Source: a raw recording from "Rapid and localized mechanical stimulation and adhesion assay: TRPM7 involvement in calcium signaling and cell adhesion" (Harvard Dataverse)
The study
The authors vibrate a soft gel beside single human umbilical vein endothelial cells (HUVECs), record intracellular calcium, and test how substrate adhesion and the ion channel TRPM7 affect the response.

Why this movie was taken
It is one of many single-field recordings collected to compare TRPM7 siRNA with non-targeting siRNA. This one is a non-targeting control, electroporated 2 days earlier, on a fibronectin-coated 20 kPa polyacrylamide gel at 37 C. Left: DIC. Right: same field, YPet/ECFP ratio of the Cameleon calcium sensor (higher = more calcium), log colour scale: blue <=1.5, cyan 2.0, green 2.7, yellow 3.7, red >=5. Brightness follows sensor fluorescence; colour in dim areas is unreliable. 40x widefield, about 0.4 µm per pixel (inferred). 34 frames over 787 s, unevenly spaced: every 30 s from 0 to 150 s (frames 1-6), a gap, then about 6-13 s apart from 246 to 337 s (frames 7-19), then every 30 s. One stimulus falls in the gap: a glass probe is set on the gel about 6 µm from the cell edge, briefly vibrated (about 207 Hz) and lifted. The vibration is not filmed; its exact time and the probe position are not logged. Channels are smoothed and background-subtracted, with no bleach or drift correction.

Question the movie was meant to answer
Does the cell's calcium ratio differ before and after the vibration and, if so, where in the cell and with what time course?

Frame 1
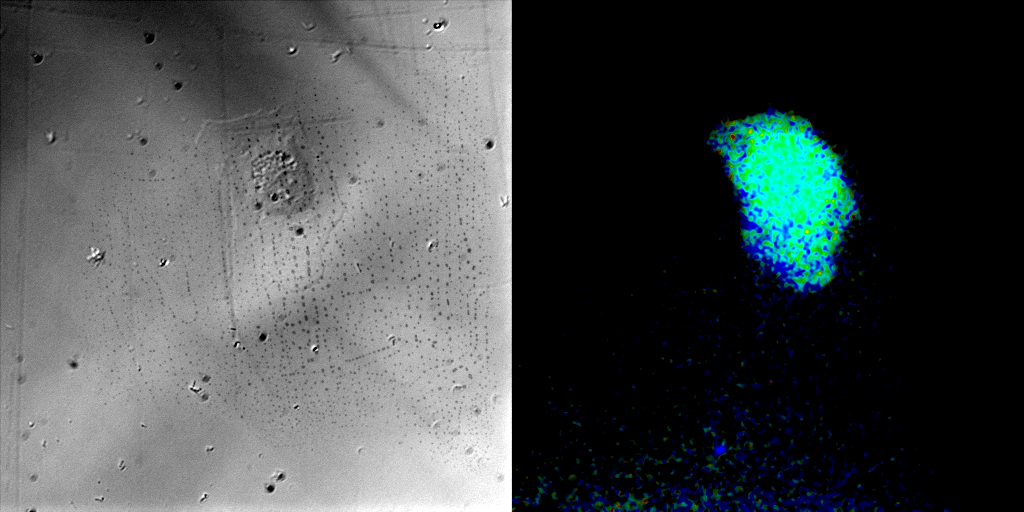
A single endothelial cell sits spread on a soft gel with no visible neighbour, so it has no cell junctions and its fibronectin-bound integrins, linked to actin, are its main mechanical contact. In DIC its thick centre holds a cluster of granules and vesicles, with a smoother area beside it that is probably the nucleus; the surrounding lamella is so thin that its border is only a faint line.

An endothelial cell normally keeps cytosolic calcium near 100 nM, thousands of times below the level outside, by pumping it out across the plasma membrane and into the ER. Opening membrane channels, or IP3 receptors on the ER, can therefore raise it within seconds. Cameleon reports this because calcium-bound calmodulin folds onto its peptide partner, bringing ECFP and YPet together and raising FRET. The vibration will pull on the cell through the gel and its adhesions, testing whether that force opens such a route. As a non-targeting control, this cell should still have its TRPM7.

For now the cell appears to be at rest: the ratio is close to 2.0 through the well-labelled body, with no local hot spot or wave front. The speckled high and low values at the margin lie where sensor signal is weak, so they are not evidence of calcium microdomains. One frame cannot show whether this baseline is steady.

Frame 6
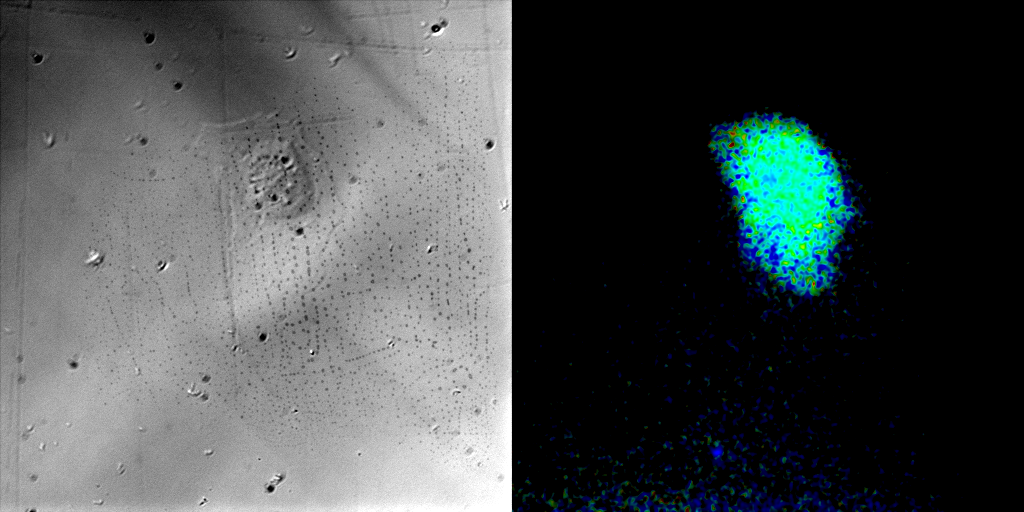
The cell holds its resting calcium steady through the whole pre-stimulus period. This is the sixth frame, so by the acquisition schedule about 150 s have passed, and it is the last view before the vibration. In every frame the well-labelled body stays near a ratio of 2.0, and no rise spreads or persists. A small, slightly lower patch in the centre of the last frame is no larger than the frame-to-frame flicker.

A flat ratio means calcium entry and leak from the ER are being balanced by the pumps, probably PMCA and SERCA, with no visible spontaneous oscillation, which endothelial cells can show. Sampling every 30 s could still miss a brief spike.

The sensor-filled outline keeps its shape, so the cell neither retracts nor spreads detectably. The granules change their pattern somewhat, which may be ordinary vesicle traffic, but a slight focus shift makes this uncertain. The cell therefore provides a usable baseline for the vibration.

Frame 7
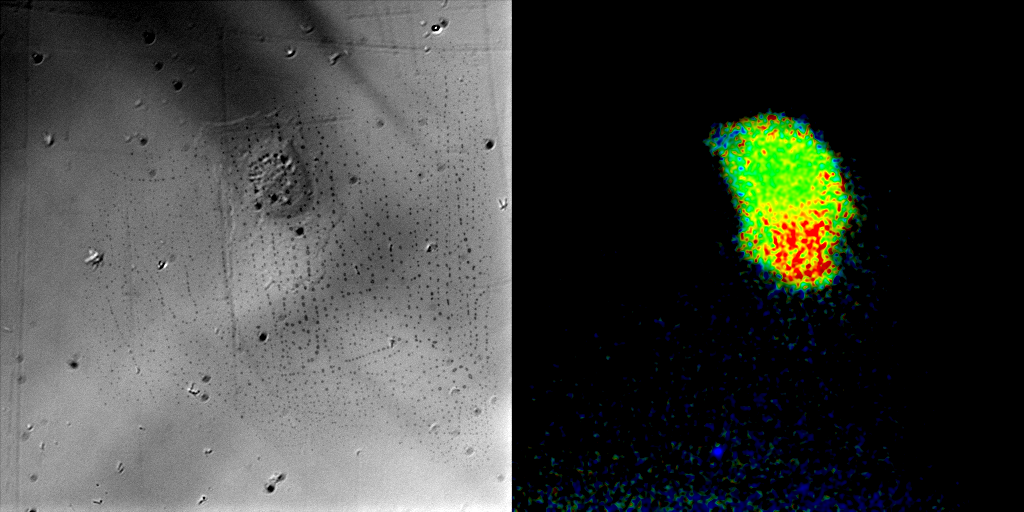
The cell has answered the vibration with a large rise in cytosolic calcium that already reaches all of it. This is the seventh frame, about 246 s by the schedule and the first after the unfilmed stimulus. The granular central body has risen from about 2.1 to 2.9-3.1, while the opposite end, beyond the granules, has risen from about 1.9 to 4 or a little more, with intermediate values between.

This gradient suggests that calcium enters or is released mainly at the high end and spreads inward as buffers and pumps take it up. That end probably faced the probe, though its position was not logged. In HUVECs vibrated in the same way, removing external calcium abolished most responses and stretch-channel blockers weakened them (PMC3203865), so channels there, perhaps TRPM7, are a likely first route, with ER release adding to it; a small membrane tear is another possibility. A thin lamella would also exaggerate the rise, having much membrane for little volume.

At the same end, the margin has become ragged and folded in DIC, although the sensor-filled outline has not drawn in. The cell's edge has therefore been locally strained, is ruffling, or was slightly damaged. The onset of the response, and perhaps the peak at this end, were missed.

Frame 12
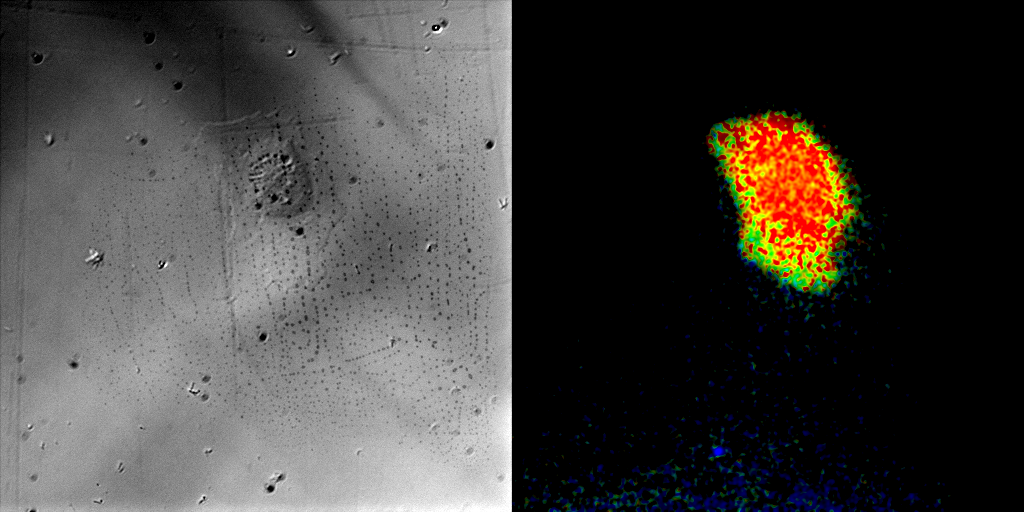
The calcium rise now engulfs the whole cell, with the granular body climbing past the end that was high first. The body goes from about 3.1 to a peak near 4.7 in about 20 s by the schedule, then eases only to about 4.5. The first end, meanwhile, never climbs above its opening value of about 4 and slips to about 3.6. The gradient has reversed, and it stays reversed if each region is compared with its own rest (about 2.2-fold in the body, 1.9-fold at the end); the dim signal there still leaves the exact value unsure.

A body that ends up higher than the source is hard to explain by calcium diffusing in from one persistent leak. More likely, IP3 and calcium reaching the body opened IP3 receptors on its ER, with entry helping to sustain the high level. In HUVECs under this kind of vibration, blocking phospholipase C or emptying the ER left mainly local responses (PMC3203865), which fits. The thin end probably turns over sooner because it has much pump-bearing membrane for little volume. A tear there is now less likely, unless it resealed.

The ragged margin at the first end persists, but the sensor-filled outline does not pull in, so the cell does not visibly contract as its calcium peaks.

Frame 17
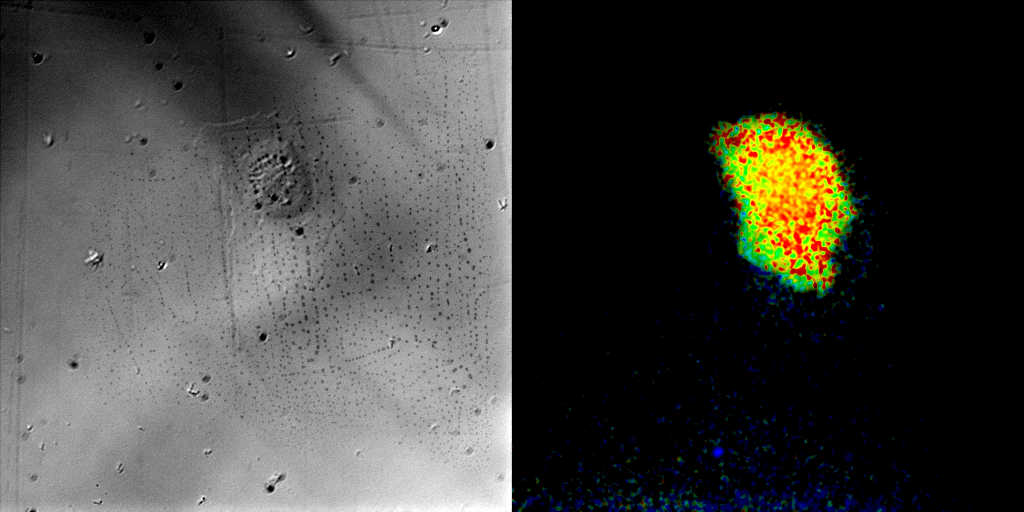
The cell has begun to clear its calcium, but slowly. Over about 40 s by the schedule, the granular body drifts from roughly 4.5 to about 4, still nearly twice its resting ratio. The fall is broad, with no second wave or new hot spot, so PMCA and SERCA pumps are probably now outpacing supply throughout the body as IP3 falls or ER stores run down.

Unopposed pumps would usually act faster, so some calcium is probably still entering, perhaps through store-operated channels or TRPM7; the ratio cannot separate these. Bleaching is unlikely to explain the drop, since six earlier exposures left the baseline flat.

The first-responding end is patchy but stays below the body in every frame, at about 3.4-3.7. It hardly falls over this interval, so the gap between the two narrows a little because the body is catching up in clearance. The ragged margin at that end is starting to smooth, and the outline holds with no visible contraction, so the cell stays attached despite prolonged high calcium.

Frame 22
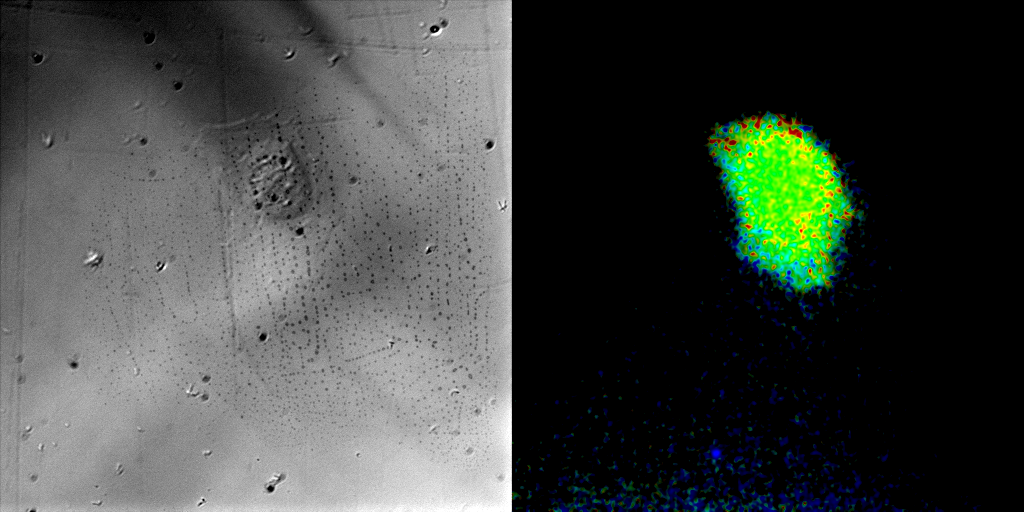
The cell is now clearing much of its calcium load. Over about 110 s by the schedule, the granular body falls from about 4 to 3, which removes about half of the excess it still carried above rest and brings it roughly two-thirds of the way down from its peak. No second wave interrupts the descent, so removal by PMCA and SERCA now clearly exceeds entry and release. The supply is probably fading as IP3 is broken down and mechanically or store-opened channels close, but the ratio cannot show which source stops first.

The end beyond the granules, which responded first, drops from about 3.6 to 2.5, clearly below the body and closer to its own rest. This strengthens the idea that it clears sooner, though its sensor signal is dim; the high specks on the opposite margin are equally unreliable.

The ragged line along that end is no longer visible, so the edge has smoothed again as calcium falls. A lasting membrane tear should have kept calcium high and let sensor escape. The falling ratio and well-filled, stable outline instead suggest an intact or resealed cell that is recovering while still attached.

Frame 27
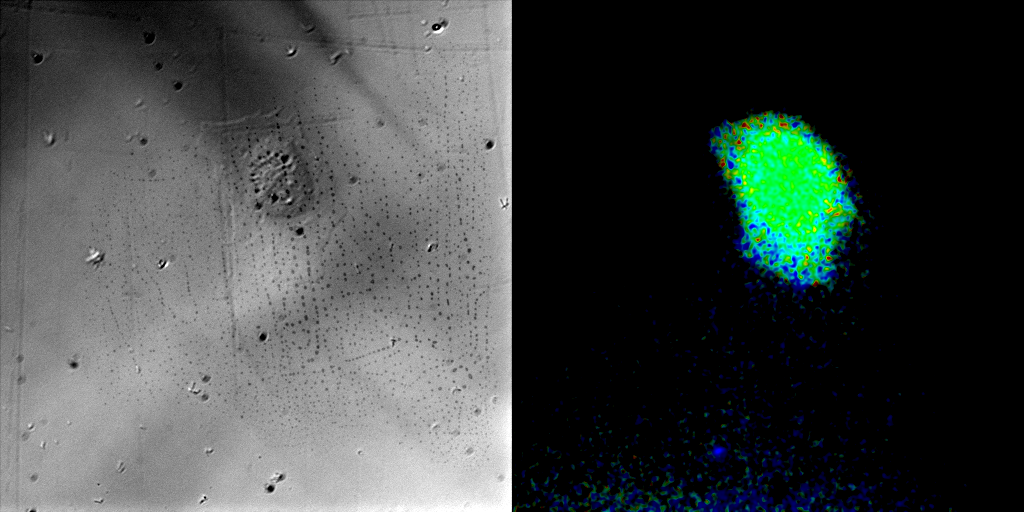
The cell is in the slow tail of its recovery. Over about 150 s by the schedule, the ratio in the granular body eases from about 3.0 to 2.5, still above the resting 2.1. Most of the drop comes in the first 60 s and around 520-550 s, with little change between.

Slowing is expected as calcium nears rest, because PMCA and SERCA work more slowly when less calcium is bound to them. A small remaining influx, perhaps store-operated entry refilling the ER, could also delay the return; the ratio cannot separate these. Slight YPet bleaching could now add to the fall after so many exposures.

The end that responded first falls to about 2.0, within noise of its own rest of 1.9, and lies under the body in every frame. This better supports earlier clearing there, although its dim signal still limits confidence. No oscillation or second wave follows. Most of the outline holds, but the thin tip of that end loses about 1-2 µm of its sensor-filled margin, so the lamella there may be thinning or withdrawing slightly; this is near the limit of what so dim an edge can show.

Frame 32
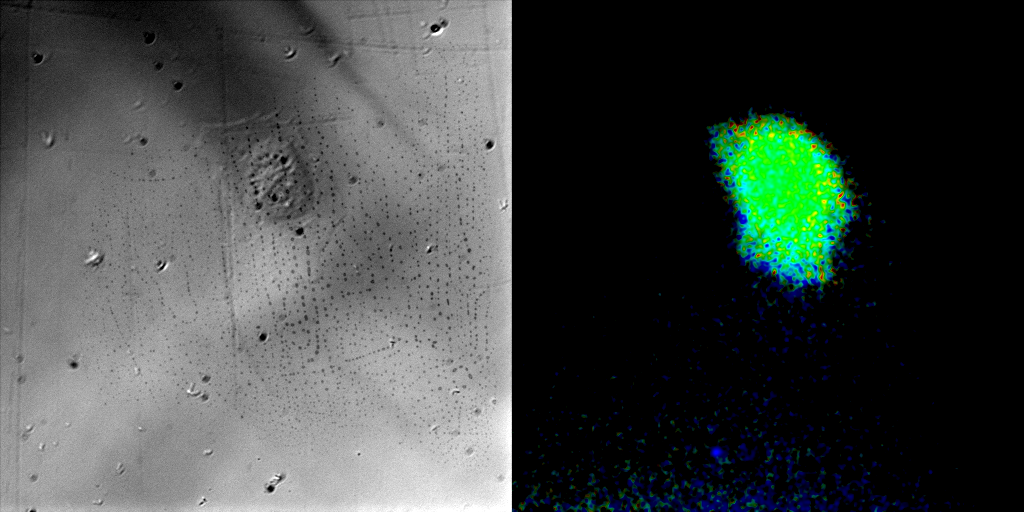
The cell's recovery has stalled and slightly reversed. By the schedule, the ratio in the granular body eases to about 2.4 by 637 s, then climbs over roughly 60 s to 2.6-2.7 and stays near there in the last frame. The change is small, but it holds across three frames and exceeds the scatter of the resting baseline, so it is more than flicker.

The rise is broad, with no visible wave front or clear return to the end that responded first, which stays below the body at about 2.1-2.2. This argues against a new tear there. A modest renewed entry, perhaps through store-operated channels, or a weak release through IP3 receptors from a partly refilled ER could briefly outpace the pumps. YPet bleaching would lower the ratio, but the granules blur and shift slightly at about the same time, so focus or background drift could still raise it. The outline shows no new contraction with the rise.

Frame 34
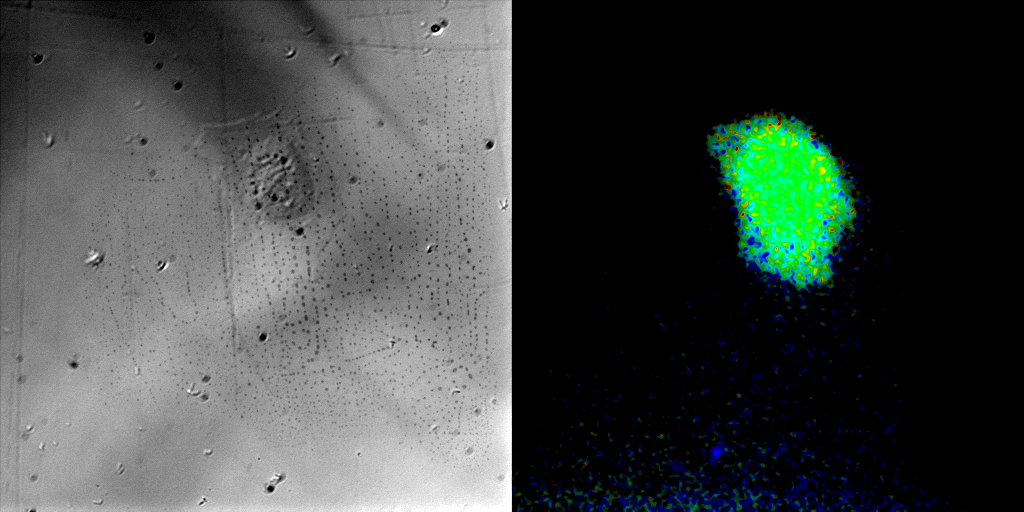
The cell ends the recording above its resting calcium level, without completing its recovery. Over the last 60 s by the schedule, the ratio in the granular body stays near 2.5-2.6, against 2.1 before the vibration. The small late rise has therefore lasted about two minutes, easing only slightly, which makes flicker an unlikely cause. It neither grows into a second wave nor falls like a brief spike, so entry and removal may have balanced at a new, slightly higher level, perhaps through store-operated channels still refilling the ER. Focus or background drift could produce the same offset. Faster bleaching of ECFP than YPet could too, but a second control cell from this dish returned to its starting ratio or just below it under a similar exposure series, so that is less likely.

The first-responding end remains slightly lower and noisier at 2.2-2.3, which is also about a fifth above its own rest, so the offset is cell-wide. Nothing suggests a growing leak or detachment. Overall, this control cell shows a large post-stimulus rise, highest first at one end, then cell-wide, followed by minutes of incomplete recovery. Its trace alone cannot assign the entry to TRPM7; that needs the siRNA comparison.

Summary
A resting endothelial cell keeps cytosolic calcium low by pumping it out and into the ER, so opening membrane or ER channels raises it quickly. Times here follow the acquisition schedule. From 0 to 150 s this isolated, adherent cell holds a ratio near 2.1 in its granular body and 1.9 at the thin end beyond it. At 246 s, after the unfilmed vibration, that end reads about 4 and the body about 3. By 266 s the body peaks near 4.7, while the first end stays at about 3.9 and then slips lower. Local entry or release probably started the response, with IP3 receptors then recruiting the body's ER, as blockers suggest in HUVECs vibrated the same way (PMC3203865). Pumps, probably PMCA and SERCA, then gain on supply: the body reads about 4 near 320 s, 3.0 near 430 s, 2.5 near 580 s and 2.4 near 640 s. From about 670 s it returns to 2.5-2.65 and stays there to 787 s. At the first end, the margin turns ragged by 246 s without drawing in, then smooths by about 430 s. From about 490 s its sensor-filled tip lies 1-2 µm further in, a small shift at a dim edge.

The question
Yes: the calcium ratio differs clearly before and after the vibration. Frames 1-6 give a flat baseline. Frame 7 shows the rise strongest at the end beyond the granules; frames 8-10 show the body catching up and overtaking it, and frames 11-29 a slow decline, in which the body loses half its excess in about 100 s. Frames 30-34 show incomplete recovery with a small late rise.

The movie answers the question partly. Size, spread and recovery are clear, but onset and perhaps the first end's peak fall in the gap, and the probe position is unknown. With one cell and no unstimulated control, it cannot separate vibration from probe contact, or assign the response to TRPM7. Control cells also vary: another in this dataset barely responded to a first vibration and strongly to a second.

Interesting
1. The body is already raised when imaging resumes, yet takes about 20 s more to peak and then exceeds the end that led, even relative to each region's own rest. Calcium or IP3 may diffuse first and ER release follow, which would explain the reversed gradient. Confidence is moderate, because the unknown stimulus time prevents a wave speed and the thin end is dim. Faster imaging with IP3-receptor or phospholipase C block, and separately calcium-free medium, would test it.

2. The body settles near 2.55 after falling to 2.4, and the first end also ends about a fifth above its rest. Store-operated entry might hold a raised set point, and might also explain why this cell clears over minutes while two other responding control recordings fall most of the way in about one to two minutes. Focus or background drift could mimic the offset; unequal bleaching is less likely, since a control cell from the same dish returned to its starting ratio. Confidence is low. Unstimulated cells under the same exposures, an Orai blocker and an ER calcium sensor would distinguish these.

3. Minutes of high calcium bring no large retraction, although calcium-calmodulin can activate myosin light-chain kinase. The only edge changes are the passing raggedness at the first end and a possible 1-2 µm withdrawal of its tip once calcium has mostly fallen. Adhesions may resist contraction, or contraction may be too small to see. Confidence is moderate for the absence of large retraction, low for the cause. Traction force microscopy with a myosin reporter, with and without myosin inhibition, would test this.

